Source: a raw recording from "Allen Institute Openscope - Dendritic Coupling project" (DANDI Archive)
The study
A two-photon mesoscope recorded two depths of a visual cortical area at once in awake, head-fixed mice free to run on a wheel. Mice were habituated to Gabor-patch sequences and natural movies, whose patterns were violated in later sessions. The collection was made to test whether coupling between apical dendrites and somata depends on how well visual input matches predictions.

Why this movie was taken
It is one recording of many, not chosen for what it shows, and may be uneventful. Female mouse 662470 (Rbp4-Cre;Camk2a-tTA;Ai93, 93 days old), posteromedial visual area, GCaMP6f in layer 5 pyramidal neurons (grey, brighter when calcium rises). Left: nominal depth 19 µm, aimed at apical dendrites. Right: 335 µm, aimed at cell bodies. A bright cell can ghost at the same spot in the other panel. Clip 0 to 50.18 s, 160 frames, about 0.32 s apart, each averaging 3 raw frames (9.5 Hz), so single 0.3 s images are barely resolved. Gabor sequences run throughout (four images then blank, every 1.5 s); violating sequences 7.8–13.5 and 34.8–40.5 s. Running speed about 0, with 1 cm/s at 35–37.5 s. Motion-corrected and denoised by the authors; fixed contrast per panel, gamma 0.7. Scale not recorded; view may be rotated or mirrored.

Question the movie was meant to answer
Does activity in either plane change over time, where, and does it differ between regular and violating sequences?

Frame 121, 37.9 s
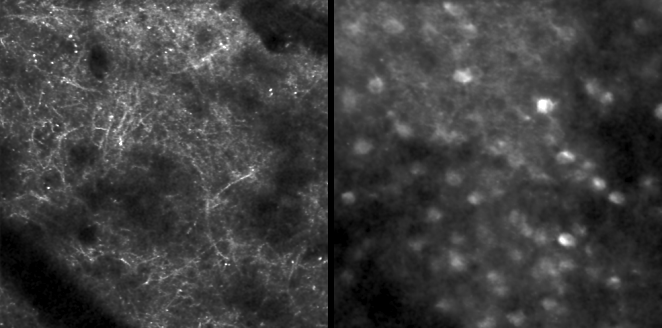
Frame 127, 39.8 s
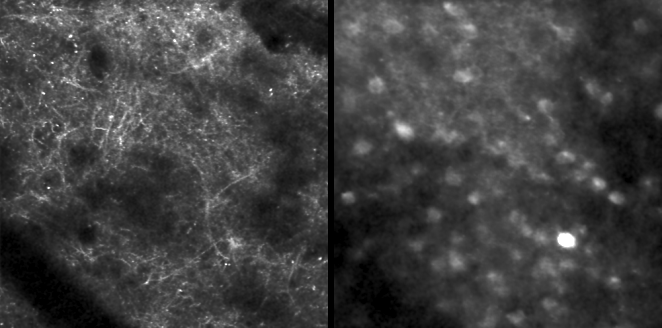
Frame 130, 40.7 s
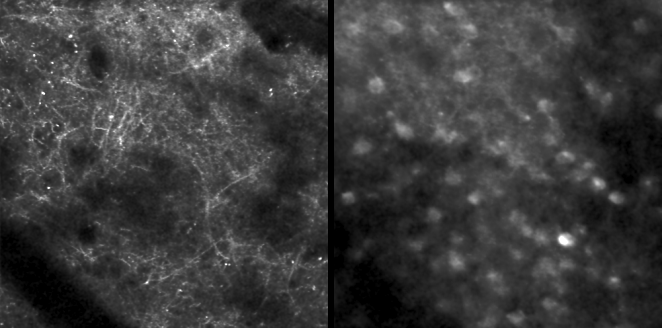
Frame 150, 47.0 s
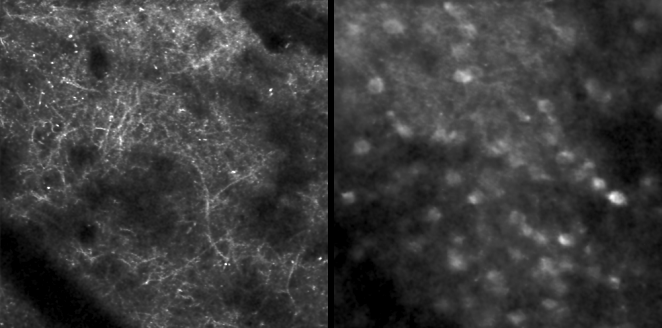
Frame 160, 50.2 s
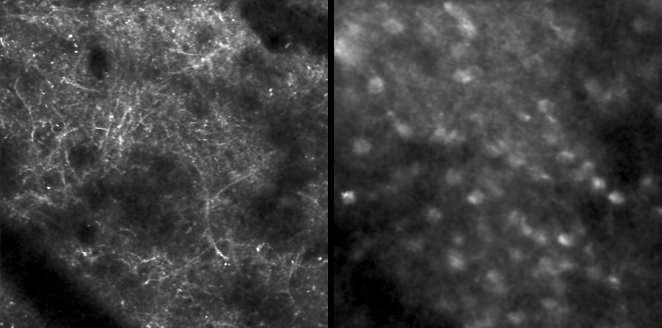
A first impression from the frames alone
Largest tuft event of the clip has no matching strong somatic burst. Seen: at 45.8-46.1 s (frames 146-147) a long branch, a forked branch and separated segments light together and have nearly gone by 46.4 s. In the deep plane only weak edge rises accompany them. The upper central soma is still bright from its 44.8-45.1 s burst, and the diffuse upper-left glow is also raised at 45.8 s. Known: tuft events without a somatic partner are rare in visual cortex (PMC6974354). Inference: the owner is most likely a soma outside the deep plane, and the out-of-focus upper-left glow is an additional candidate. A dendritic calcium spike with little somatic output is the less likely but more important alternative. The forked branch also lit at 11.7 s with a right-edge soma that later burst at 37.2 s without it, so ownership is inconsistent on timing alone.

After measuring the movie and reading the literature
Large dendrite flash without a clear cell-body partner
In one event, twelve separate pieces of upper dendrite flashed together for about half a second while no cell body in the deeper image fired strongly, most likely (but not proved) because their cell lies outside that image; five of the twelve had flashed weakly without the other seven 34 seconds earlier.

What cannot be settled comes first: naming the owner of these dendrites needs the whole session or a z-stack, and neither is available. The cause below is inference.

What is seen is one event. At about 46 s a long branch, a forked branch and ten shorter pieces of surface dendrite brighten together, peak one frame later and are mostly gone by 46.4 s. It is the largest tuft event of the clip by active area (860 pixels, next 574). It is branch-shaped, its surroundings stay dark and no frame is repeated.

In the cell-body plane no strong burst accompanies it. The best timed rise, 0.15, is the lowest of 13 tuft-event frames in this movie, and no deep pixel is clipped at 146-149. The event was picked because it stood out, so that rank is descriptive. Two somata, at the right edge and the bottom, do rise weakly on time; both burst more strongly at other times without these branches. The upper-left glow starts a frame early and recurs three times alone. Small deep patches beside the branches are probably bleed-through: half of ten events tested share the offset.

How often does this happen? In five movies 4 of 53 tuft-event frames lack a deep rise above 0.2, where about 24 would be expected by chance; with other thresholds the count runs from 1 to 11. Tuft events therefore tend to coincide with deep bursts, and this one is at the quiet end. In identified V1 layer 5 cells few tuft events lack a proximal signal (PMC6974354), which favours an unsampled soma over a spike without output. The enrichment cuts the other way a little: owners are not so often unsampled, or the population so quiet, that such events are common.

At 11.7 s five of the twelve segments, including the fork, lit weakly while seven stayed dark. All twelve then fired with equal kinetics. That shows co-timing, not shared ownership, since simultaneous components from possibly different cells also match more often than separate events (12% against 2%). The five also carry small signals the seven lack. One tuft firing in part and then whole, or two neurons firing together, both remain open.

The whole event did not recur in two other clips of this mouse, one poorly aligned; in the well-aligned clip one segment did light over 37% of its pixels. No source paper was found. What is left as new is a single further example of known behaviour.

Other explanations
1. Tuft spike with little somatic output in an imaged cell, about 12%. For: the edge and bottom somata rise weakly on time; ex vivo, dendritic calcium can exceed somatic when few spikes are evoked (PMC6974354). Against: the bottom soma at 10 and the edge soma at 119 burst three to four times more strongly with none of these branches; but somatic events can fail to reach the tuft, so this does not exclude them.
2. Two neurons: right-edge soma owns the five-segment group, another cell the seven, about 18%. For: edge soma burst at 38 with the five and rose at 147; the five have small extra signals the seven lack. Against: co-timing at 146-148; edge burst at 119 left the five dark.
3. Upper-left glow, about 5%: one frame early, three recurrences without the branches.
4. Upper central soma, under 3%: burst at 143-144; four other bursts above 0.3 (8, 16, 106, 118) lit none of the branches.
5. Artefact of motion, splicing or denoising, under 3%: branch-shaped, surroundings dark, no repeated frame. Not tested on undenoised data.
6. Violation or running: the event lies in regular sequences with running about 0; one event cannot test either.

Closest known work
Nearest: PMC6974354 (Francioni 2019; opened). V1 layer 5, GCaMP6, soma, trunk and tuft of the same neurons. Same: widespread correlated tuft transients; few distal events without a proximal one; branch-specific events 3.8%; about 40% of somatic events fail to reach the tuft. Different: parent cell identified there, unknown here; PM instead of V1. Left as new: only one further example, in PM, without an identified owner.
PMC6821494 (Kerlin 2019; passages): motor cortex; independent dendritic events rare but commoner in layer 5 tufts; soma or trunk recorded with the dendrite.
PMC13537764 (passages): frontal layer 5 tufts and somata; cites Otor 2022 for independent hemi-trees, which was not found or read.
PMC10860604 (passages): related stimuli, different cells for soma and dendrite.
PMC10192216: abstract only.

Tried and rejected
Deep patch at (202,200) as the owner's trunk: it tracks the branch best of 83 ROIs (r 0.63, and 0.34 without the event), but sister patches sit at a similar offset from other segments; since only 5 of 10 events show that offset, a trunk or out-of-focus process is disfavoured, not excluded. Clipped somata hiding a burst: no deep pixel saturated at 146-149. Unusually fast decay: ordinary. Fork at 38 as a crossing dendrite: the Y, bead and far-right segment all relight, overlap peaks at zero shift, r 0.55. Equal kinetics as proof of one neuron: weak, see above. Matching the two candidate somata across days: both fall outside or at the edge of the shifted fields (inference).
Could processing make it? Averaging three raw frames blurs onset order below 0.3 s but should not erase a strong somatic burst, because somatic signals here last several frames. The clip is 480 of 37,409 raw frames, so rarity and ownership cannot be judged from it. The authors' denoising could change weak amplitudes and was not testable.

